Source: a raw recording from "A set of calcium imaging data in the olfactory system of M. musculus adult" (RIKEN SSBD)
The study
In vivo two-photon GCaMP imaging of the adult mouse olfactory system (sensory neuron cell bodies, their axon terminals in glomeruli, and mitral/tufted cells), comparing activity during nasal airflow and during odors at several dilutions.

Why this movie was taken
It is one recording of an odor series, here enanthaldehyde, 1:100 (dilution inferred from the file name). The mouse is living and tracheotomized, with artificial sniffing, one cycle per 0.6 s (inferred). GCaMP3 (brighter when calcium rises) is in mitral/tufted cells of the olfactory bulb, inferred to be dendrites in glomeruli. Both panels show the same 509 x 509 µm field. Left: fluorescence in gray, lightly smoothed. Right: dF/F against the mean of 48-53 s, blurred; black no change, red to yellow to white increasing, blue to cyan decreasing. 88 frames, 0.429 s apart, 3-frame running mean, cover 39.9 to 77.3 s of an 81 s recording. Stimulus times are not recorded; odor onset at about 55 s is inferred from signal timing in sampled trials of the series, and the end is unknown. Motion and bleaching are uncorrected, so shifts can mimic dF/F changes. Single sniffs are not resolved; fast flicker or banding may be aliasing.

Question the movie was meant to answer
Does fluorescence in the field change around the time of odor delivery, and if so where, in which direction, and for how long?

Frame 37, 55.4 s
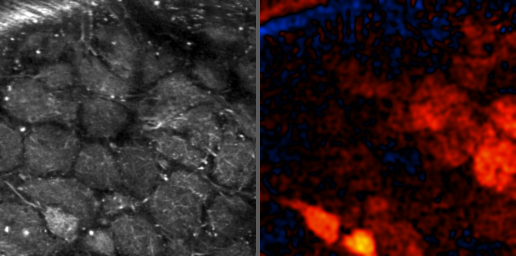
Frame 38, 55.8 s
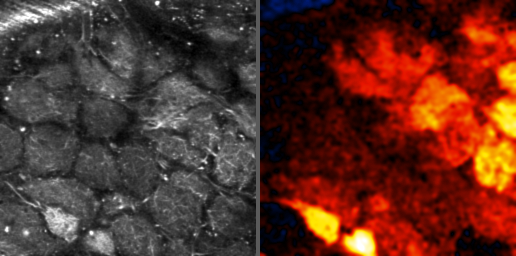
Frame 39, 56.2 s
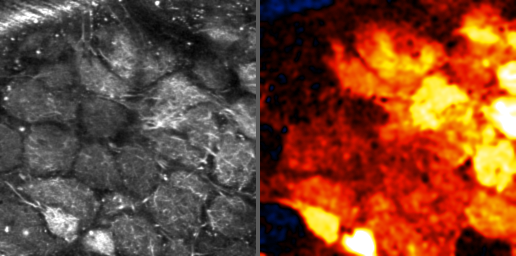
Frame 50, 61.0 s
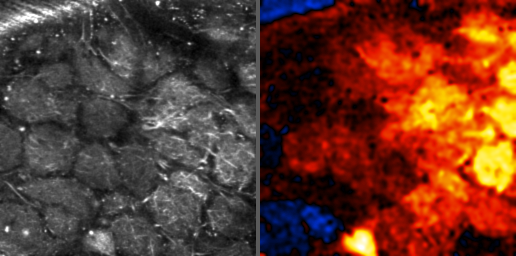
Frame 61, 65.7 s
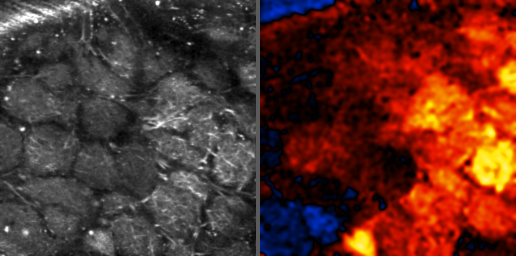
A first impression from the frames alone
One of the first glomeruli to respond collapses within about two seconds and then stays below baseline to the end. Seen: this glomerulus fills at 55.4 s and about doubles by 55.8 s. It loses most of its signal by 57.1 s, is below reference from 58.4 s, and is still about 20% below at 77.3 s. The adjacent lower-margin glomerulus stays strongly active until 67.0-67.4 s, so odor was probably still present. The notes report the same sequence in a second trial. Inference: very sensitive receptor neurons may enter depolarization block or adapt, presynaptic inhibition may close their terminals, or a tonic airflow-driven input may be lost. The suppression outlasts the likely odor period by about ten seconds, which a brief inhibitory response would not easily explain.

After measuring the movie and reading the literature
One early smell glomerulus dims during strong odor
When a strong odor reaches the nose, 1 of 21 responding regions in the mouse smell centre flares for about two seconds, then drops below its resting glow, loses most of its spontaneous flicker and stays that way for at least 19 seconds, while its neighbour keeps responding.

What cannot be tested should come first. These two movies show only output-cell dendrites, at one dilution, in one field, without recorded odor times or axon-terminal imaging. They show that a glomerulus dims; they do not show why.

A glomerulus gathers axons of sensory neurons sharing one receptor and passes their signal to mitral and tufted cells. I cut the field into 26 approximate parcels; 21 respond to the odor in both trials. Exactly 1 of those 21, in 2 of 2 trials, goes more than 10% below rest and stays there. This lower-left glomerulus peaks at +132% at 56.2 s, crosses baseline by 58.0 s and settles about 20% below until the movie ends. Its lower-margin neighbour stays active until about 67 s, so odor was probably still arriving. It is among the earliest to rise, though not the first in the main movie once scan order is corrected.

Could processing have made this? Motion, focus and saturation do not account for it: shifts are under half a pixel, texture is kept and the glomerulus above is unchanged. Removing the three-frame average leaves the collapse. The excerpt ends at 77.3 s, so recovery may simply lie outside it. An unknown detector offset changes the percentages, not the direction.

Several measurements narrow my first account. Rapid decline is not unique: two nearby parcels also lose most of their response by 60 s, one ending 6-7% below rest. Equal-length windows reduce the loss of resting flicker from fivefold to 3.2- and 3.7-fold, still the largest fall of 26 parcels in both trials. The glomerulus is among the brightest at rest, but second in the other trial. A weakly responding left-edge patch also ends about 10% low, and flicker does not predict suppression across the field.

Lost flicker and lost resting brightness together suggest that ongoing input stopped. A silent region that dips 4-6% during odor recovers around odor end while this glomerulus does not, which argues against simple lateral inhibition. My inference is sensory neurons driven until they stop firing.

The nearest opened paper, PMC11633753, reports the same kind of response to other odors, finds it in axon terminals despite blocked presynaptic inhibition, and models it as depolarization block with a late rebound. What remains new is the odor, the artificial sniffing, the flicker measure and the early onset. The dataset's own paper was not found and may plot this trial. This is probably a new example of a known effect.

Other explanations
1. Bulbar inhibition of the mitral/tufted dendrites (feedforward, lateral or granule): about 18%. For: the silent left region dips 4-6% during odor in both trials, and parcels 7 and 16 beside A also decline quickly, as a local inhibitory process might cause. Against: the left dip is back near baseline by 66-74 s when B falls, while A does not recover; the published equivalent is also in nerve terminals.

2. Presynaptic GABA-B/D2 inhibition of terminals, as the first reader suggested: about 6%. Against: antagonists did not change the adaptation index in the published case. Not tested here.

3. Intrinsic afterhyperpolarization or spike adaptation, or inverted post-odor suppression: about 8%. For: inverted OFF responses persist for seconds after odor (PMC13066794). Against: A's suppression starts while odor is probably present, and stronger responders such as B return to baseline without it.

4. Motion, focus, bleaching, saturation, running mean or display artefact: about 2%. Against: checks.

5. Elevated pre-odor reference: about 1%. The pre-odor range is -7% to +10% in the main movie and the late level lies outside it.

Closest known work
NEAREST: PMC11633753 (opened), Sci Adv 2024, ethyl tiglate and hexyl acetate, GCaMP6f. SAME: a sensitive glomerulus responds briefly to strong odor and falls below baseline during it, in mitral/tufted dendrites and nerve terminals, with a delayed rebound long after the odor; explained by depolarization block. LEFT AS NEW: another odor (enanthaldehyde is not named in the passages I read), artificial sniffing, the measured loss of resting fluctuation, an onset that is still early at this dilution, and no rebound by 77.3 s.

PMC11908152 (opened): non-monotonic mitral/tufted glomeruli explained by inhibition; explicitly not rapid adaptation.

PMC13066794 (opened): persistent inverted responses in mitral/tufted glomeruli, after offset rather than during odor.

PMC4585128 (opened): 30 s odor reduces later glomerular responses for minutes, attributed to the periphery; no below-baseline drop in the passages returned.

PMC13116878 (opened): stable glomerulus-specific basal activity, partly airflow-evoked.

PMC4219419 (opened): nothing relevant in the passages returned.

Tadres 2022 and Lecoq 2009 are known only as citations in opened papers.

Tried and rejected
Focus or motion: rejected. Raster timing as the reason A looks first: partly valid; after correction A is in the earliest 13% or 2%. Running mean: undone, A still peaks at 56.2 s and is below baseline by 58.0 s. Collapse as A's unique feature: rejected, parcels 7 and 16 also decline quickly; only the undershoot is unique. Fivefold fluctuation loss: reduced to 3.2-3.7-fold with equal windows. A as brightest glomerulus: not upheld in the second trial. Baseline fluctuation predicting suppression across the field: no support, pixel correlations +0.11 and +0.10, wrong sign, with vessel and edge noise present. A process at A's upper left brightens with A (+28%, +39%) and is -11% and -7% late; does not settle cell type. Sniff-locked activity: not resolvable at this scan rate.

